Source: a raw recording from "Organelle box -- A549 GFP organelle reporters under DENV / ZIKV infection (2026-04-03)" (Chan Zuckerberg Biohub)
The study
Live A549 human lung adenocarcinoma cells, each well carrying one GFP-tagged organelle marker, were imaged in 3D every 6 h on a spinning-disk confocal, either uninfected (two wells) or infected with Dengue or Zika virus. The collection allows organelle markers to be compared across these conditions. Virus dose is not given.

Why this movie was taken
It is one field of an uninfected control well (B6), one of 17 uninfected fields with this marker; nobody chose it for what it shows. Left panel: GFP-tagged MAP1LC3B, a marker for autophagosomes, as a maximum projection that may not span the cells' whole depth, shown with gamma 0.7; the brightest parts can saturate. Right panel: label-free phase of the same field, one plane. Both are grey, with contrast fixed across movies of this marker. Scale 0.352 µm per pixel; fluorescence is reduced in size. Only 4 frames, at 0, 6, 12 and 18 h after the first; filming began a few hours after virus was added to the infected wells. Cells can move, divide or detach unseen between frames. Bleaching, drift and focus are not corrected. Fields of one well may overlap and are not independent replicates.

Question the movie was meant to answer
Without virus, do the amount and distribution of the MAP1LC3B signal, and the number, shape and arrangement of the cells, change or stay the same over 18 h?

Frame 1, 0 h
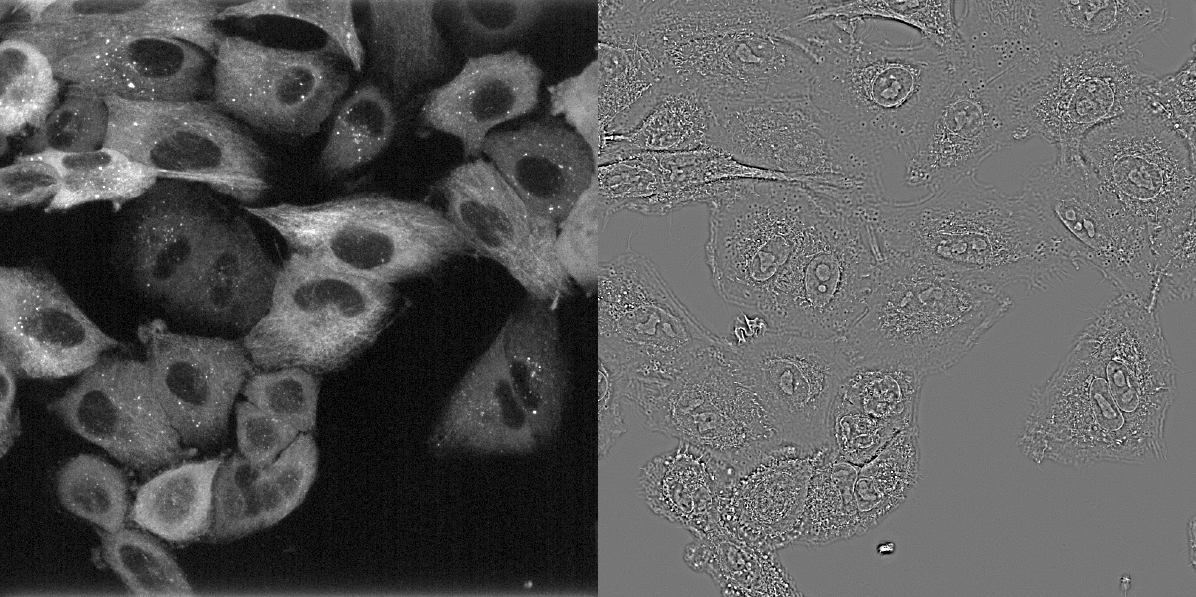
These A549 cells are lung adenocarcinoma epithelium growing as a subconfluent sheet, each carrying GFP-tagged LC3B. In other work, most LC3B is soluble in the cytosol until the conjugation machinery attaches it to phosphatidylethanolamine on forming autophagosome membranes, where it concentrates into puncta. Autophagosomes then fuse with lysosomes, whose acid quenches GFP, so puncta count reflects the balance between formation and clearance, not flux. This uninfected well tests how far that balance, and the cells themselves, drift over 18 h without virus.

At the start the cells look healthy and show a basal autophagy pattern. In most, LC3B is diffuse in the cytoplasm and weaker in the nuclei, with a modest number of small puncta, often near the nucleus, and a few larger ones. Cells at the right edge differ: diffuse LC3B fills nucleus and cytoplasm about equally and puncta are not evident, as if the reporter stays soluble. Several cells show fine fibrous LC3B texture, probably the protein associating with microtubules, as its name implies; in one central cell it converges on a notch in the nucleus. Diffuse level differs about fourfold between cells, most likely from unequal expression, yet the dim, broad cell with two nuclei still forms puncta. Apart from the main group, two closely pressed cells lie with nuclei side by side, told apart by a border and unequal LC3B. Open substrate leaves room to migrate and divide.

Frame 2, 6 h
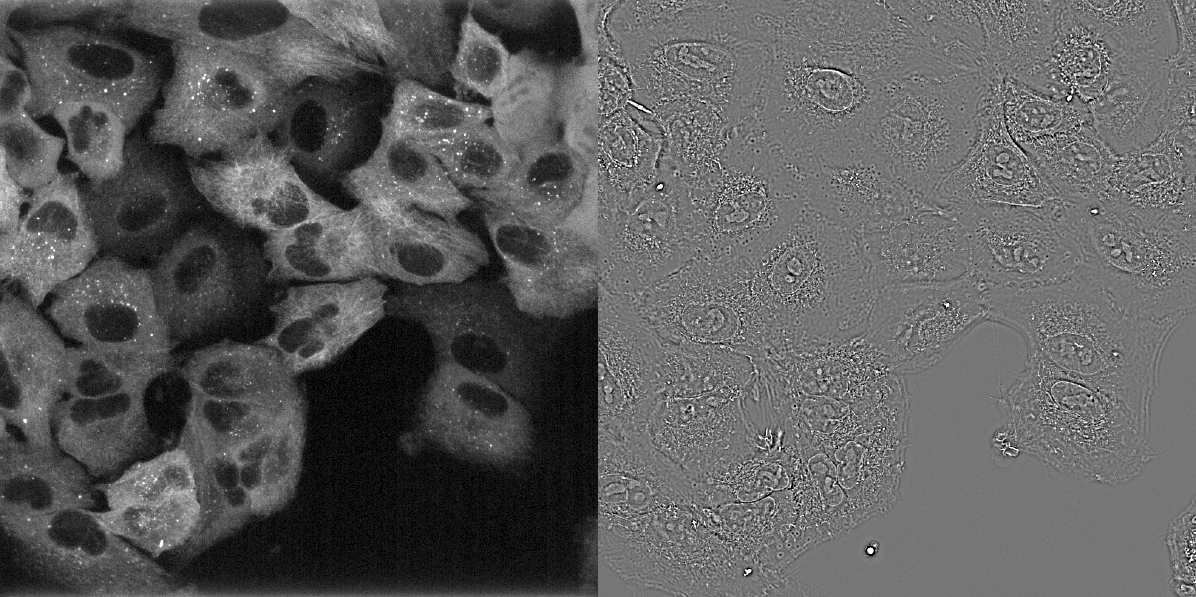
The epithelium has become a more continuous sheet while its autophagy stays heterogeneous. Cells have migrated and spread into the central gaps, raising cover from about 70 to 80% of the field and leaving mainly the lower open substrate. The field now holds roughly 40 cells instead of just over 30, so some division is likely, but no mitosis is caught, and cells may also have entered from outside.

Where the dim binucleate cell lay, there are now two dim mounds of cytoplasm, each with one nucleus and little LC3B signal between them. They could be two cells that were closely apposed, or one cell stretched thin between its nuclei, so my reading of a true binucleate is doubtful. The isolated pair has stayed together at the open edge. Lobed or fragmented-looking nuclei are more evident, possibly from imperfect nuclear reassembly after mitosis, though cells without nuclear breakup could also deform this way.

LC3B puncta are conspicuous beside the nucleus in several cells, including a very dim one in the upper centre, but sparse in the dim pair, where the juxtanuclear group seen at 0 h is gone. Fibrous LC3B persists in the central cells, radiating beside lobed nuclei. There is no uniform autophagic response, and local puncta differences could reflect either formation or clearance.

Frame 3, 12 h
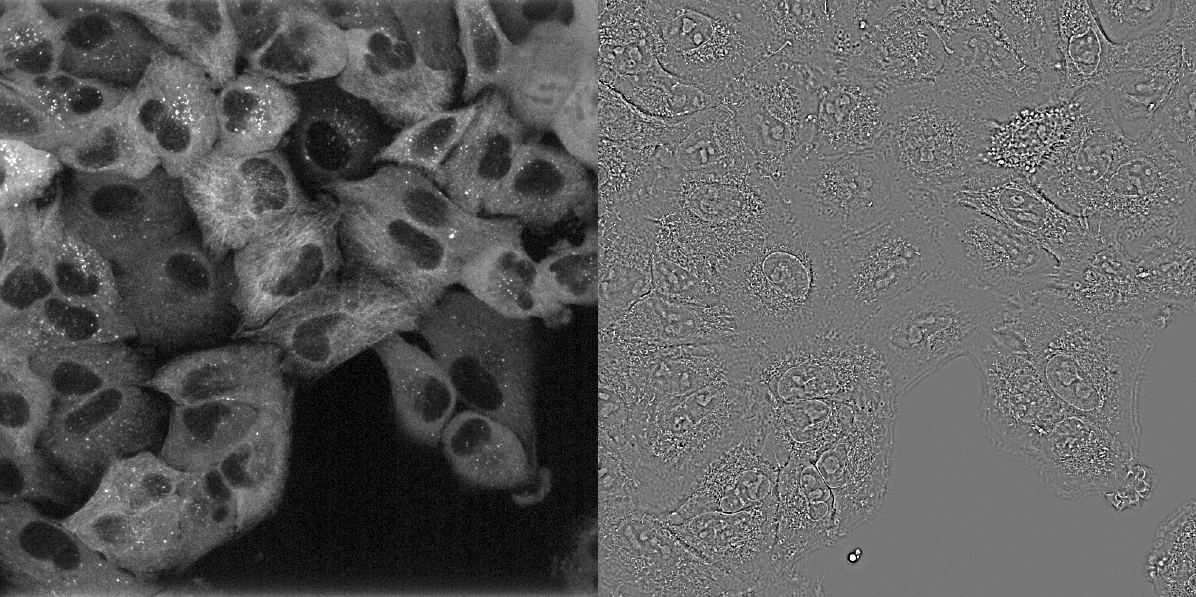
The sheet is becoming more crowded by probable division, and several cells now hold dense LC3B clusters beside the nucleus. These clusters are confined to the upper and left parts of the sheet and are tighter than most at 6 h, while bright puncta for the covered area as a whole have hardly changed. Autophagosomes have therefore built up or gathered in individual cells rather than across the population.

In the group projecting into open substrate, two cells have become three: the large dim cell is joined by two smaller, similarly bright ones, probably daughters of its former neighbour, though immigration is possible. In the upper sheet, a broad cell with scattered puncta is replaced by two compact cells with clusters, perhaps another daughter pair. The lower gap remains largely open.

Puncta stay beside the nucleus of the very dim cell and sparse in the dim pair, so these patterns can persist for hours; the dim pair again shows no clear border, leaving one cell or two unresolved. Central cells keep strong fibrous LC3B with few puncta, consistent with microtubule association rather than more autophagosomes. Two of them now appear to have single notched or rounded nuclei where lobes looked separate, which weakens my suggestion of fragmentation.

One compact, puncta-bearing cell is strongly granular and refractile in phase but keeps a clear nuclear outline, so it is not in open mitosis; it may be retracting or stressed, and death is not established.

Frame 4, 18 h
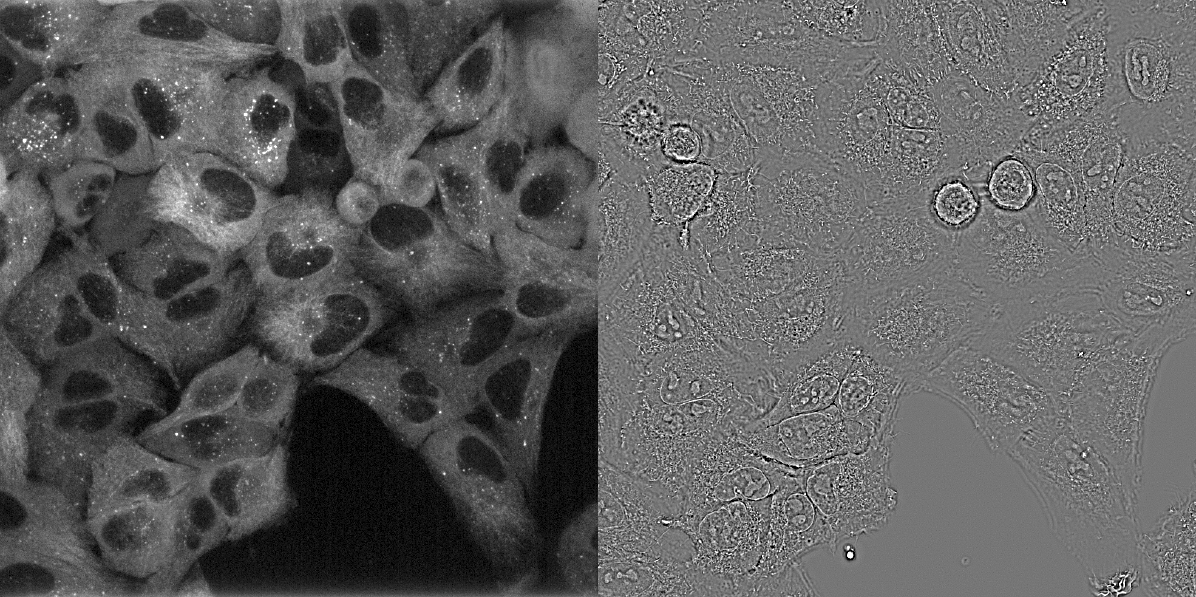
The epithelium keeps proliferating and spreading, still without a field-wide autophagic response. Two small, rounded cells sit side by side above the centre, with faint strands between them in phase, a vague darker centre in the LC3B signal and few or no puncta. They are probably sisters finishing division. In other work LC3 puncta are reduced in mitosis (PMC5129964), which would fit. Their mother may be the granular cell seen nearby at 12 h, but mitosis takes only 1 to 2 h and that cell then had an intact nucleus, so division now would not explain its earlier granularity. At the left, a refractile cell with a lobed nucleus has a matching LC3B outline; a small round body and a vacuolated one beside it lie over flat cells without a matching rounded LC3B shape, so they may be detached or dying cells above the sheet.

The very dim, puncta-bearing cell has apparently become two dim neighbours with few puncta, as if low expression was inherited. The cells projecting into open substrate have elongated and fanned out, so spreading still competes with crowding.

Autophagy shifts cell by cell. Two upper cells hold the densest juxtanuclear clusters; one lies where a clustered cell lay at 12 h, so the state can probably last 6 h. The central fibrous cells have gained modest puncta in or beside their nuclear notches, where fibres converge, probably because autophagosomes gather near the centrosome along microtubules. Faster formation or slower lysosomal clearance could explain either increase.

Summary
A549 epithelial cells combine migration, spreading and division with basal autophagy, in which cytosolic LC3B is recruited to autophagosomes and lysosomes later clear them. At 0 h the sheet had central and lower gaps, and LC3B was mainly diffuse, with scattered puncta and fibrous texture in some cells. By 6 h cells had covered most of the central gaps. At 12 h the sheet was more crowded, several cells had dense juxtanuclear puncta clusters, and the group projecting into open substrate appeared to have three cells instead of two. At 18 h two small, rounded neighbours with few or no puncta were probably sisters finishing division, while the projecting group had spread into elongated shapes around the remaining gap. Throughout, puncta varied between neighbours: most cells kept few. Fibrous LC3B persisted, probably along microtubules, and cells at the right edge kept diffuse LC3B in nucleus and cytoplasm alike without evident puncta. The population therefore grew and rearranged without a shared autophagic response. Six-hour gaps make most cell identities and lineages inferences.

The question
Partly answered. The cells clearly changed: counted by eye, they rose from just over 30 to about 50, cover rose from about 70 to 87% of the field, and cells became smaller on average, although migration across the field edge and possible drift prevent attributing the whole gain to division. LC3B distribution changed little overall: diffuse signal, sparse puncta and fibrous texture appear in all four frames, while individual cells gained or lost clusters, most visibly at 12 and 18 h. Puncta per covered area ended flat or slightly lower, depending on how bright a punctum must be, so there is no field-wide rise. Typical diffuse level over the covered area barely changed; the brightest cells became less frequent, but turnover of cells and uncorrected bleaching or focus leave the amount unresolved. One field cannot represent uninfected wells: across three other uninfected fields, bright puncta per covered area rose by nearly half in two and fell slightly in one.

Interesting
1. Fibrous LC3B converges beside notched or lobed nuclei in central cells from 0 h onward, with puncta gathering in or near the notches only at 18 h. A centrosome-centred microtubule array may indent the nucleus and gather autophagosomes. Moderately sure of the association, unsure of the cause. Test: label tubulin, centrosomes and nuclei, then use nocodazole.

2. Neighbouring cells differ strongly in puncta, and a very dim cell had more than some brighter ones at 6 and 12 h, while bright right-edge cells showed none. Autophagic state may therefore vary independently of reporter level. Fairly sure of the variation; the mechanism is open. Test: bafilomycin, a tandem RFP-GFP-LC3B reporter and a lipidation-deficient (G120A) mutant to exclude aggregates.

3. Several cells show lobed or multiple nuclear areas, notably in the lower group from 6 h; other uninfected fields show them too, so they need no virus. This could reflect mitotic errors, nuclear deformation or overlapping cells. Unsure. Test: a histone marker with a membrane marker, imaged every few minutes in 3D through division.

